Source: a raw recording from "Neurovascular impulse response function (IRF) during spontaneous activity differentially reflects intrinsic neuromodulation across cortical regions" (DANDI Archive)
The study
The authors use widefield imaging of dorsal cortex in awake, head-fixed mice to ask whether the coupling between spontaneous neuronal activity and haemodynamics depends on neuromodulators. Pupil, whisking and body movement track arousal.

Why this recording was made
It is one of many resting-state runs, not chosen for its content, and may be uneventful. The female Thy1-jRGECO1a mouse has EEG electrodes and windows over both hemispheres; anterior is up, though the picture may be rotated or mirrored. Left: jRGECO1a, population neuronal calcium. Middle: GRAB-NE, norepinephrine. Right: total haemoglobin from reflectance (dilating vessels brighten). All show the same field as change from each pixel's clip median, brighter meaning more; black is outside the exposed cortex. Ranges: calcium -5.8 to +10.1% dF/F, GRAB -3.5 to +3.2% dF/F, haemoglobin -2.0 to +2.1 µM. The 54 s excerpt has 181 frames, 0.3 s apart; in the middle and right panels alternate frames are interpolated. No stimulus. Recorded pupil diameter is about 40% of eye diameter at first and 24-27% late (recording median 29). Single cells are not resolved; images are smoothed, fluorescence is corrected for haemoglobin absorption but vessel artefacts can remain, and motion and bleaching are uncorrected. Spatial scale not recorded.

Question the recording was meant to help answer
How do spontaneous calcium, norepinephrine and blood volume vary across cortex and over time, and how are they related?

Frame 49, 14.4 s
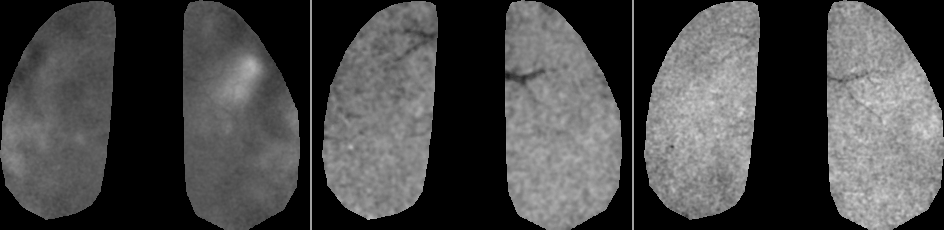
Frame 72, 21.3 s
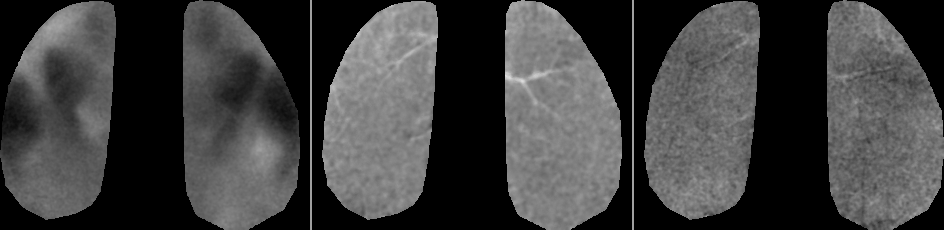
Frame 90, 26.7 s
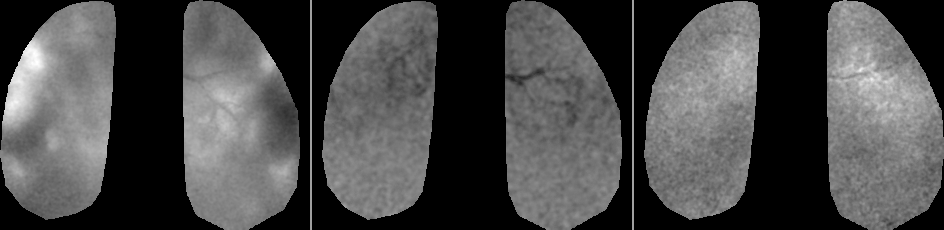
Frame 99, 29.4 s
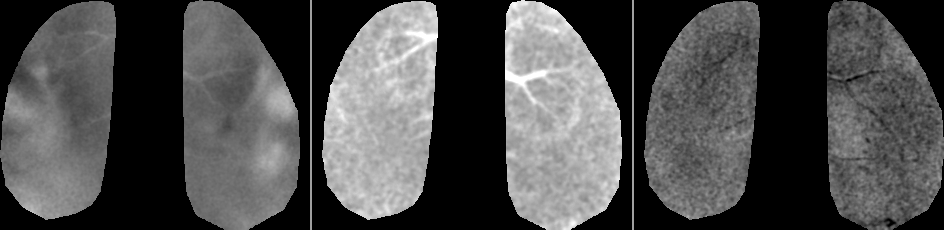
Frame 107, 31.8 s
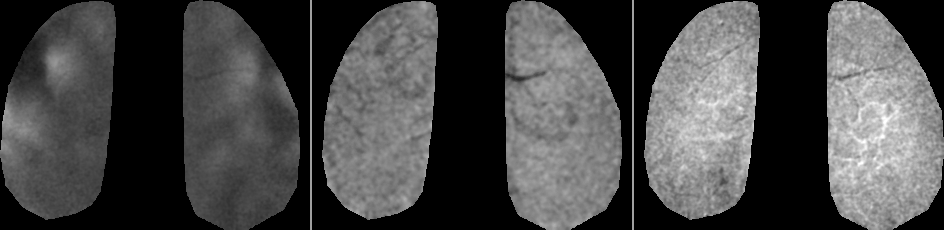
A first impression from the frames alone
A thin oblique strip keeps reappearing as an active or spared ridge between two suppressed territories. Seen: a narrow band at nearly the same position and angle stands above its surroundings at 9.0, 12.3, 23.1, 24.6 and 30.6 s and faintly at 49.2 s. At 30.6 s it is a curved line separating a deep frontal trough from a deep, sharply bordered lateral trough; at 23.1 s an approximate mirror is visible opposite. The notes treat these moments as broad troughs. Known: somatosensory cortex has sharply bounded body-part fields with dysgranular or transitional zones between them. Inference: the strip may be such a zone or a limb representation with separate thalamic drive, so it escapes when neighbouring fields go down.

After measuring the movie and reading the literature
A narrow cortical strip that stands out repeatedly
In two resting mice a thin oblique strip along a border in sensorimotor cortex repeatedly stood brighter than the cortex on both sides, always in the same place, sometimes because it was active and sometimes because it fell less than its neighbours.

Resting calcium in this mouse contains a thin oblique strip in the image-right hemisphere, running from anterolateral to posteromedial. It is present in 6 of the 6 moments the first reader named, plain in 5 and weak at 24.6 s. In 19 frames, about 12 separate episodes, it exceeds both flanks by 0.5% dF/F, and its position varies by only 2.1 px. The same mouse's other run shows it in the same place in 11 frames, about 8 episodes. A second mouse shows a similar strip in both hemispheres in both runs, on lines fitted by eye. It does not lie on a vessel.

How unusual is it? In the main clip the count is in the 99th percentile of random lines, but the line was chosen on those frames. In the unseen run it is in the 90th, and other patches give more ridge frames. What is secure is the fixed position, not exceptional strength.

'Active or spared' are both right: 9 of 19 frames have the strip above its median by 0.5% and 8 of 19 below it by as much. The stricter case, strip up while both neighbours are down, occurs in 3 of 19 frames here and 0 of 11 in the other run. It can also be a dark line. A quiet septum that varies less than its neighbours therefore explains a good part.

What is it? Connectivity maps place it on the lateral side of a border seen in both mice and both hemispheres. Its flanks predict 86-92% of its signal, and equally large residuals are found a few pixels away. Even so, the strip residual correlates with one small ipsilateral frontal spot in 2 of 2 runs of this mouse (r=0.54, 0.51; shift-null maxima 0.26, 0.27). I did not run that test on the second mouse's strip lines. There, left and right residuals covary (r=0.49, 0.55), which they do not clearly do in the first mouse. A somatosensory subfield with a frontal partner would behave this way, but the zone's identity is inference, and separate thalamic drive is untested. A travelling wave fits frames 77-79 only; spread faster than 0.3 s cannot be seen.

The dataset record does not mention the strip; the full paper was not available. The nearest paper I opened, PMC10097678, discusses transitional and dysgranular zones beside mouse forelimb cortex from evoked activity. What may be new is only the repeated spontaneous ridge at one strip in two mice. Mapping forelimb, hindlimb, whisker and mouth in the same animals would settle it.

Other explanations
1. Low-gain septum that varies less than its neighbours and so looks spared. For: SD dips to 2.02-2.17% near the strip against 2.4-2.8% in flanks; dark ridges also occur; strip up with both flanks down in only 3 of 30 frames. Against: strip >+0.5% while above both flanks in 14 of 30 frames; residual has a repeatable frontal partner. About 20% as the whole account; probably explains spared frames such as 103 and 165.
2. Scattered light or overlap from two fields. For: flanks predict 86-92%; most active frames have at least one flank active. Against: frames 31, 78, 134. About 8%.
3. Crest of a wave from lateral to medial sampled every 0.3 s. For: frames 77-79. Against: position sd 2-3 px over about 20 episodes, correlation with both flanks highest at zero lag; spread faster than 0.3 s cannot be seen. About 5%.
4. Vessel or haemoglobin-correction residue. Against: off vessels; HbT contrast correlation -0.17 to +0.07. About 3%.
5. Fixed expression or window edge. Against: contrast of both signs and a similar border in two mice and both hemispheres. No baseline image to exclude it directly. About 3%.
PROCESSING: subtracting each pixel's clip median shifts what counts as 'up' or 'down' and so the active/spared split, but is constant in time and cannot create an oblique ridge in some frames only. Smoothing is 0.8-1.5 px, far below the 14 px flank distance. Taking every third frame could turn fast spread into a standing ridge (rival 3). The top-down view sums depth, so layers are unknown.

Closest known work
NEAREST: PMC10097678 (opened, passages): mouse widefield calcium during passive forelimb movement; says the transitional zone between forelimb S1 and caudal forelimb motor area, and the dysgranular zone between forelimb S1 and lateral orofacial cortex, have been proposed as the rodent area 3a. Same: a narrow zone beside forelimb S1. Differs: evoked activity; no isolated strip at rest in the passages read. Left as new: repeated spontaneous ridge events at one fixed strip, in 2 mice, with the zone unidentified.
PMC9243138 (opened, passages): dysgranular zone beside barrel field responds differently from it (prefers noxious input). Differs: evoked or after nerve ligation.
PMC7026117 (opened, passages): spontaneous depolarisations matching forelimb, hindlimb and whisker maps. Same: resting activity respects body-part fields. Differs: no strip between fields.
PMC8795561 (opened, passages): silencing forelimb S1 lowers ipsilateral S1, M1, S2. Same: ipsilateral S1-M1 link. Differs: fMRI, no strip.
PMC5938399 (abstract only): barrel cortex axons in the surrounding dysgranular zone.
PMC7979949 (abstract only): area-aligned demixing of widefield data.
PMC6596702 (not in the collection, not read).

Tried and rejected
Free search for the line with most ridge frames per hemisphere: it chose other, more anterior patches with 42-55 frames against the strip's 19, so the strip is not the most prominent ridge. Frontal partners of those patches: none in mouse 335 right (r about 0), weak or none in 335 left (0.27, 0.13), unclear in 332 right (0.37, 0.28), clear in 332 left (0.54, 0.56); these do not test the strip itself. Strip seed to the opposite hemisphere in this mouse: max r 0.12-0.16, no homotopic partner. Mirror line by ridge-strength correlation: r=0.61 in main, 0.46 held out, yet few strong events there. HbT ridge following calcium ridge: none at 0-3.3 s. ICA with 18 components: no separate strip component read out.

